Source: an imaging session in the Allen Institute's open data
# Visual cortex surges when a mouse that has quit its task starts to run

For 41 minutes this mouse ran, pausing mainly to drink, and licked for water at most changes of a flashing picture. Then it quit. For the remaining 19 minutes it alternated between standing still and running, while the same pictures kept flashing and it reported none of the changes.

On average its excitatory neurons were as active in that idle stretch as before, but they swung between extremes. When the mouse set off after a rest, activity in two visual areas jumped to two and a half times its working level, then faded over half a minute even when the mouse ran on. During the rests, responses to the pictures weakened and normally quiet cells fired more. Later in each run, the working pattern came back nearly intact, yet the behaviour did not. The state of this cortex followed how the animal was moving, and how recently it had started, more closely than whether it was doing the task.

## The cells and the task

The recording covers 856 excitatory neurons in an adult male mouse, head-fixed on a running wheel: 608 in primary visual cortex (V1) and 248 in the lateromedial area (LM), a neighbouring area that V1 feeds. Each area was imaged at four depths, from about 75 to 300 µm, roughly 11 times a second. The cells made the calcium indicator GCaMP6f. "Activity" here means firing inferred from calcium, which favours bursts and misses many single spikes.

One of eight natural pictures flashed for a quarter of a second, followed by half a second of grey. It repeated until another took its place, and a prompt lick after that change earned water. About one flash in 25 was omitted. This was the mouse's fourth session with these pictures, having learned the task on others. A blank screen and a short film closed the session.

While it worked, the mouse reported 141 of 176 changes (80%), typically after 0.40 s, and licked at 4 of 23 sham changes. It ran 87% of the time, at a median of 38 cm/s. After earning about 1 ml of water it reported none of the remaining 92 changes, though it still licked at other moments.

Below, "work" means running during the first 41 minutes and is the yardstick for activity. "Rest" means standing still after quitting. "Late running" means running after quitting, at least 30 s after setting off.

The cells were sharply selective. In all, 79% distinguished among the pictures, and only about 3% fired detectably in any one flash cycle. That was enough: the population identified the picture on every one of 2,800 held-out flashes during work. Activity did not wear down with time, staying within about 10% of its mean in every five-minute stretch of work.

## Setting off after a rest releases a surge

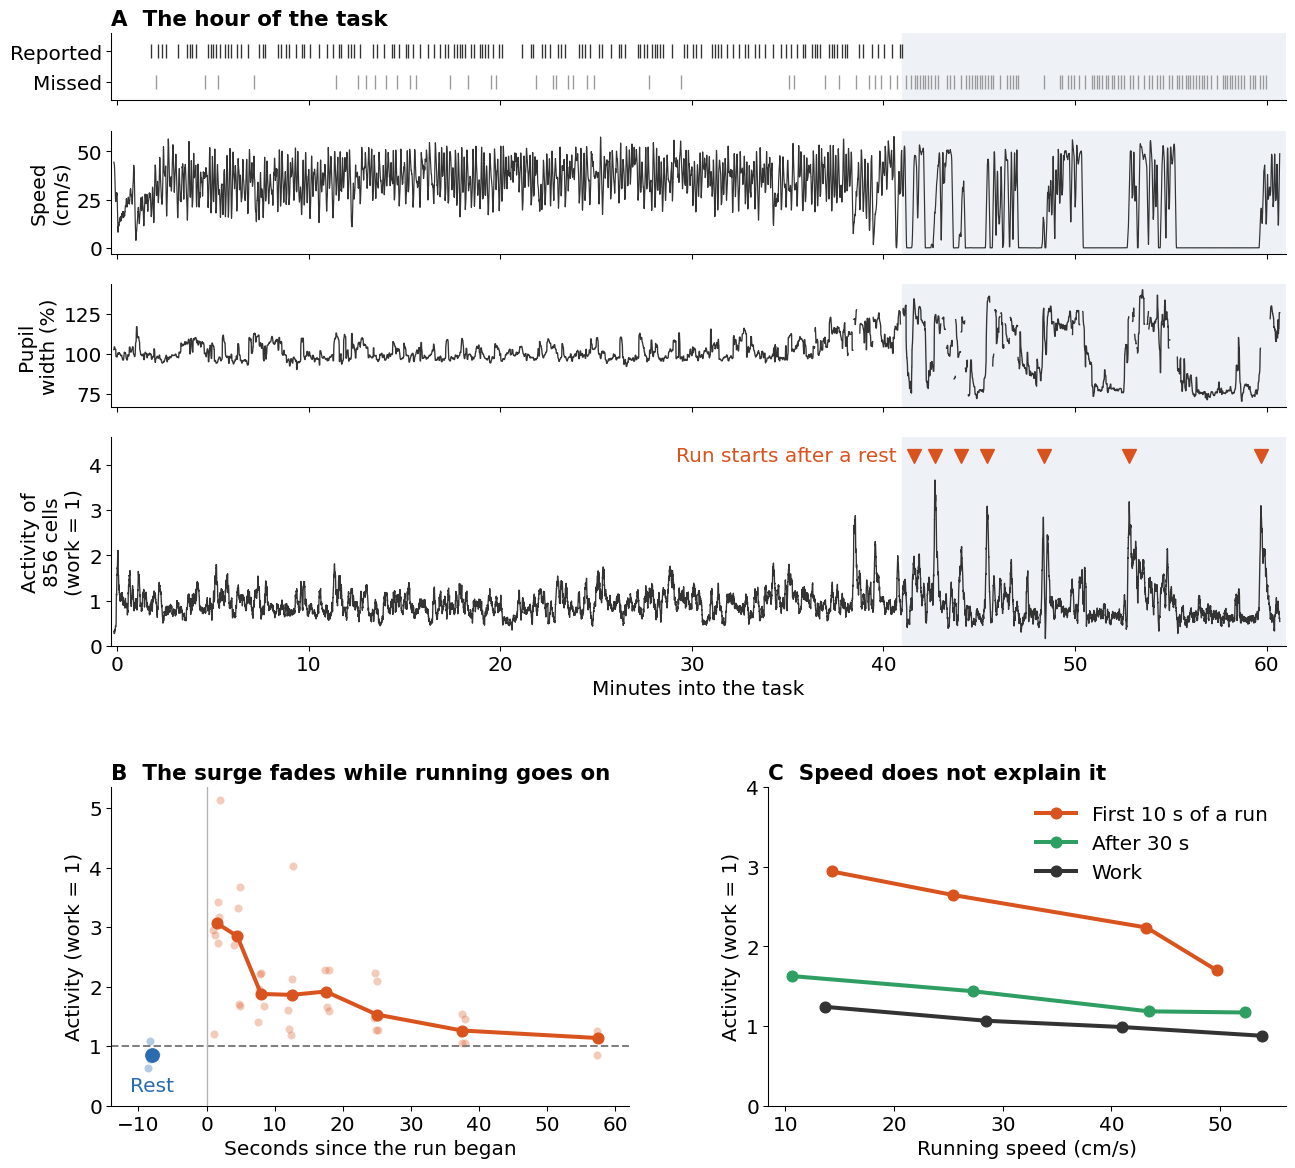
Seven times during the task, the mouse began to run after standing for between 22 s and more than four minutes (panel A; shading marks the time after it quit). Every start brought a surge. Over the first 10 s, activity while running averaged 2.5 times the working level for the same pictures, with single episodes ranging from 1.7 to 3.5. V1 and LM rose about equally, and all eight imaged planes took part. Individually, 23% of cells exceeded a limit that 1% would pass by chance. A later start midway through the film brought a surge too.

The surge decayed with a time constant of about 12 s, uncertain between 5 and 20 s, and settled at 1.2 times the working level (panel B; pale dots are single episodes). The mouse ran in bouts of typically 7 s, and in the halts between them activity fell to its resting level. As the surge faded the mouse sped up, from about 20 to 45 cm/s. Faster running actually went with slightly lower activity, and the surge stood out at every speed (panel C).

The pupil, when it could be tracked, was 24% wider than in work during the surge, and still 19% wider once the surge had gone. A wide pupil was therefore not enough, although its sudden opening lets more light onto the retina and may contribute. Nor was any start sufficient: 167 restarts after pauses of 1 to 5 s, mostly stops to drink, left the following ten seconds at a median of 1.04 times the working level. Six pauses of 6 to 11 s were followed by 1.4 to 3.0 times that level.

Sideways brain movement was about as small as in work, 1 to 2 µm. A twofold surge remained with the glow of surrounding tissue fully subtracted. Some mice carrying this indicator transgene have epilepsy-like discharges (Steinmetz et al., 2017, eNeuro), but these surges were not synchronous volleys. No more than 4% of cells fired in any imaging frame.

Neither a long rest nor a narrow pupil beforehand is required. Two comparable surges, reaching 2.5 and 2.1 times over their strongest 10 s, came during spells of slow running in the last three minutes of work. The pupil, steady until minute 37, had by then widened by 14%. The animal's state was shifting before it gave up.

Other work suggests a mechanism. Both noradrenaline and acetylcholine axons in cortex become active as a mouse starts walking, but noradrenaline activity then decays, while acetylcholine activity and the wide pupil persist (Reimer et al., 2016, Nature Communications). The surge resembles the first time course and the plateau resembles the second. That assignment is a guess, since neither transmitter was measured here.

## The surge broadens tuning and recruits quiet cells

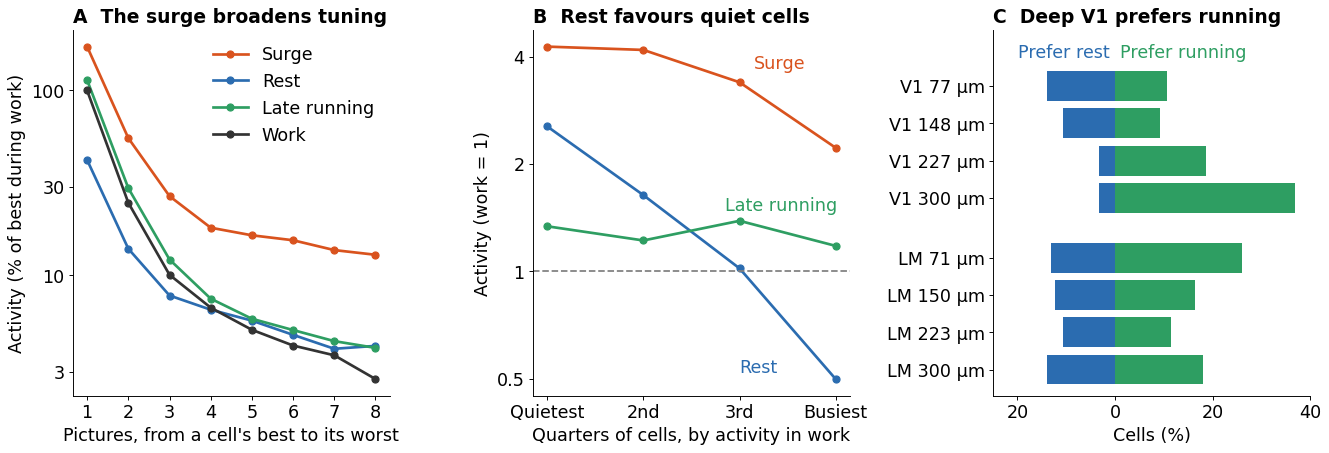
Running is often described as turning up the gain of visual cortex, multiplying all responses alike. The surge was less even. A selective cell's activity grew 1.7-fold for its best picture and 3.7-fold for its four worst (panel A), although in absolute terms the best picture still gained about seven times as much. The quarter of cells that were quietest in work became 4.3 times as active, and the busiest quarter only twice as active (panel B). The share of cells firing in a flash cycle rose from 3.0% to 5.6%.

The picture stayed legible through this. The population identified all 74 flashes shown during surges. But the extra firing bought no extra accuracy: random sets of 50 cells named the picture correctly 76% of the time in a surge and 79% in work.

This is what one would expect if many cells were briefly moved closer to threshold, by added excitation or by reduced inhibition. Inputs that normally fail to trigger spikes would then succeed, while already effective inputs would gain proportionally less. Inferred firing has a detection threshold of its own, which probably exaggerates the contrast. The plain rise in calcium at each flash grew 1.4-fold for the best picture and twofold for the worst.

## Rest weakens the picture responses, and running restores them

At rest the pupil narrowed to 78% of its working width and mean activity fell to 0.69. Responses to a cell's best picture fell to 0.42. The busiest quarter of cells dropped to half their working activity, while the quietest quarter rose to 2.6 times theirs (panel B above). The quiet cells' extra firing was mostly spontaneous: they fired about as much when a flash was omitted, and more while the mouse stood before the blank screen. In late running all four quarters returned to between 1.2 and 1.4.

The pattern of activity for each picture changed accordingly. On a scale where 1 means identical apart from noise and every cell counts equally, the two halves of the working period matched at 0.86. Work and the running bouts after quitting matched at 0.75, but work and rest matched at only 0.36. Because rests and runs alternated, slow drift of the tissue cannot explain this.

Tuning was more weakened than rewritten. With strongly responding cells given their full weight, work and rest matched at 0.7, and three quarters of the cells that were selective in both states kept their favourite picture. Sets of 50 cells named the picture 44% of the time at rest, against 81% in late running, although the whole population still managed 93%.

In V1 the effect depended on depth (panel C above). At 227 and 300 µm, 26% of cells were reliably more active in late running than at rest, and only 3% preferred rest, about the chance level. At 77 and 148 µm, 10% preferred running and 12% preferred rest. LM had both kinds at every depth. The familiar rule that running boosts visual responses therefore described deep V1 well in this mouse, while upper V1 was mixed.

Gaze explains little of the change. The eye sat in a different position at rest, which moves the picture across each cell's receptive field. But similar shifts during work lowered the match only to about 0.8, and work and rest still matched at just 0.42 when gaze was about the same. Altered inhibition is one candidate, since running is known to recruit several classes of interneuron during visual stimulation (Pakan et al., 2016, eLife). Quiet cells may be held down by that inhibition and released at rest. The smaller pupil and slightly lowered eyelid, which reduce the light reaching the retina, could also contribute.

## Stopping to drink briefly halves the response

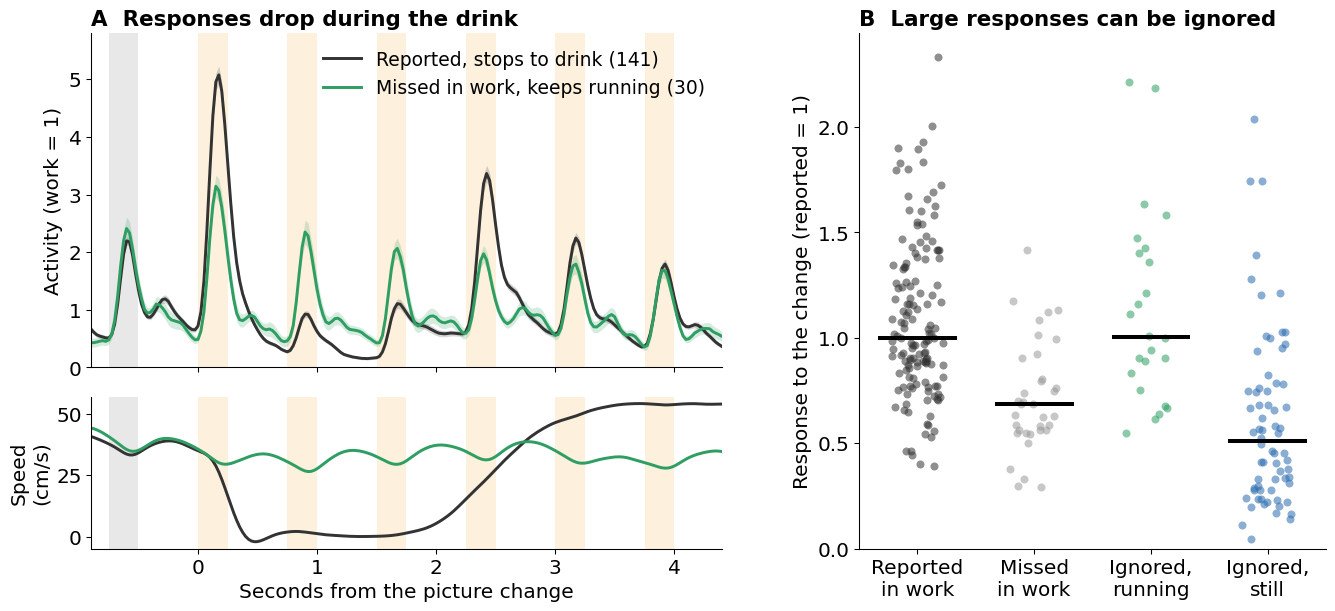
The working cortex had a fast state change of its own. On reporting a change, the mouse braked to a halt within about 0.4 s, drank, and was running again some two seconds later. Visual responses followed this cycle (panel A; coloured bands are flashes of the new picture).

The second flash of the new picture, arriving during the drink, evoked only 0.54 of the response to an ordinary repeat. When the working mouse missed the change and ran on, the second flash evoked 1.22. By the fourth flash the drinking mouse was accelerating, and the response rebounded to 1.86, against 1.11 after a miss. The pupil narrowed by only about 3% during the dip.

Much of what looks like steep adaptation after a rewarded change thus belongs to the animal's action. On the 30 misses with uninterrupted running, the responses to the first four flashes declined smoothly: 1.69, 1.22, 1.13 and 1.11.

Braking shifted the brain sideways by up to about 4 µm, and may also have moved cells out of focus. However, the diffuse signal from surrounding axons and dendrites, which should tolerate such a shift, also lost most of its response to the second flash. Withdrawal of a fast, running-related drive may contribute, but is probably not the only cause. Brief stops without water, which were rare during work, left responses at 0.86 to 1.02, so reward or drinking itself may add suppression.

## A strong change response predicts a lick only while the mouse is working

During work, the size of the population response in the first quarter second after a change predicted the report. The mouse caught 48% of changes in the weakest quarter of responses and 98% in the strongest. The median response to a missed change was 0.68 of that to a reported one (panel B above).

Most of this difference came from the pictures and their order. One picture was reported on only 9 of 21 arrivals, yet all 21 changes away from it were reported. The outgoing picture also left its mark on the cells, scaling the response to the next one by between 0.86 and 1.13. Across the 56 possible transitions, those that evoked more activity were reported more often (rank correlation 0.54). For the same transition, reported changes evoked just 6 to 13% more activity than missed ones, and the lower estimate was within chance.

These results fit a published account of this task in which depressing synapses hold the memory of the last picture, and the animal responds when fresh, undepressed inputs deliver a large signal (Hu et al., 2021, PLoS Computational Biology).

After the mouse quit, the link broke. The 68 changes that arrived while it stood still evoked only half the response of reported changes, but the 24 that arrived while it ran evoked a full-sized median response. Surges helped, yet even the changes in late running reached 0.87 of the reported response to the same pictures. None drew a report. The population identified the new picture on 91 of all 92 ignored changes. Quitting, presumably from satiety, therefore seems to have changed how other circuits used the visual signal, while the signal remained available here.

## Cells that fire in the gaps get no boost from a change

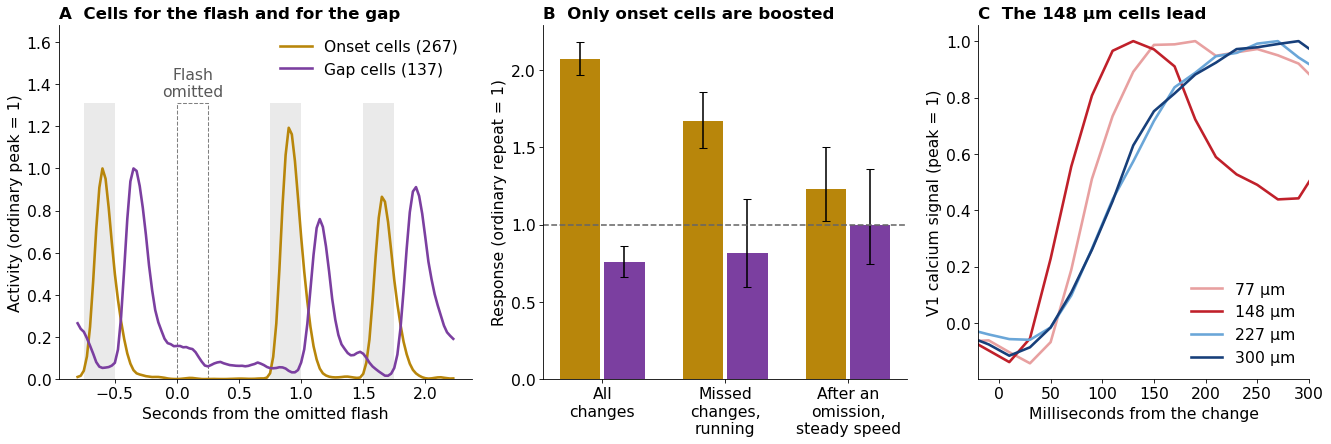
Of 404 cells with a consistent favourite picture and timing, 267 fired as that picture appeared. The other 137, a third, fired mainly in the grey gap after it, typically 150 to 260 ms after it vanished. Such gap cells occurred at every depth in both areas.

They might have been anticipating the next flash, but omissions argue against a free-running rhythm (panel A; grey bands are flashes). With no flash, onset cells fell to 1% of their usual response and gap cells to 19%. Both needed the picture. Only 12 of the 856 cells fired reliably more during an omission than during the preceding flash cycle.

The two groups treated recent history differently (panel B; error bars are 95% intervals). Onset cells responded 2.1 times as strongly to the first flash of their picture as to later repeats, or about 1.5 times in the plain calcium signal. Gap cells responded only 0.76 times as strongly. On missed changes with unbroken running the contrast persisted, at 1.67 and 0.82. After an omission the mouse often slowed and gap cells dipped, but at steady speed they were unchanged, while onset cells recovered by 23%.

Gap cells clearly lack the change boost. Whether they are truly weakened is less certain, because that effect was marginal once stops were excluded. They may be driven by the reverse contrast step as the picture turns to grey, or rebound from inhibition during the flash. Either way, the two groups could give a downstream reader complementary signals: one that stresses what is new, and one that marks what was just shown.

## The earliest responses come from about 150 µm

Responses did not begin at the deepest plane and climb upward. In V1, the calcium signal after a change reached half its peak at 67 ms at a depth of 148 µm. It took 89 ms at 77 µm, and nearly 120 ms at the two deeper planes (panel C above). Much of that 50 ms gap reflects the shape of the response: the signal at 148 µm was brief, while the deeper ones kept climbing to about twice its height.

The head start itself was 15 to 35 ms. Single cells at 148 µm typically began to respond to their best picture after 55 ms, against 70 ms at 77 µm, 90 ms at 227 µm and 78 ms at 300 µm. The 148 and 227 µm planes were scanned at the same instant, so their lag is not a product of scanning order. LM showed the same leader with less spread, reaching half its peak in 72 ms at 150 µm and 82 to 92 ms elsewhere.

This order is unexpected, because 150 µm normally lies in layer 2/3, above the layer that receives most thalamic input. Cell bodies were 12 to 13 µm across in the upper three V1 planes and about 16 µm at 300 µm, a size suggestive of layer 5. One guess is that the planes lay deeper in the cortical layers than their nominal depths imply, with the fast cells in layer 4. If so, the cells most dependent on running would be layer 5 output neurons. No anatomy is available to check this.

## How far this goes

These are observations from one mouse on one day. The surge on setting off rests mainly on seven episodes, all after the animal had quit, so the session cannot say whether a motivated mouse would show it after a similar rest. The transmitters, interneurons and synapses proposed above were not recorded. What the session does show is that the same pictures met three different cortical states within minutes: a weak response amid more spontaneous firing at rest, a broad surge on setting off, and a sparse, stable response once running was established. The last of these looked much the same whether or not the mouse acted on what it saw.

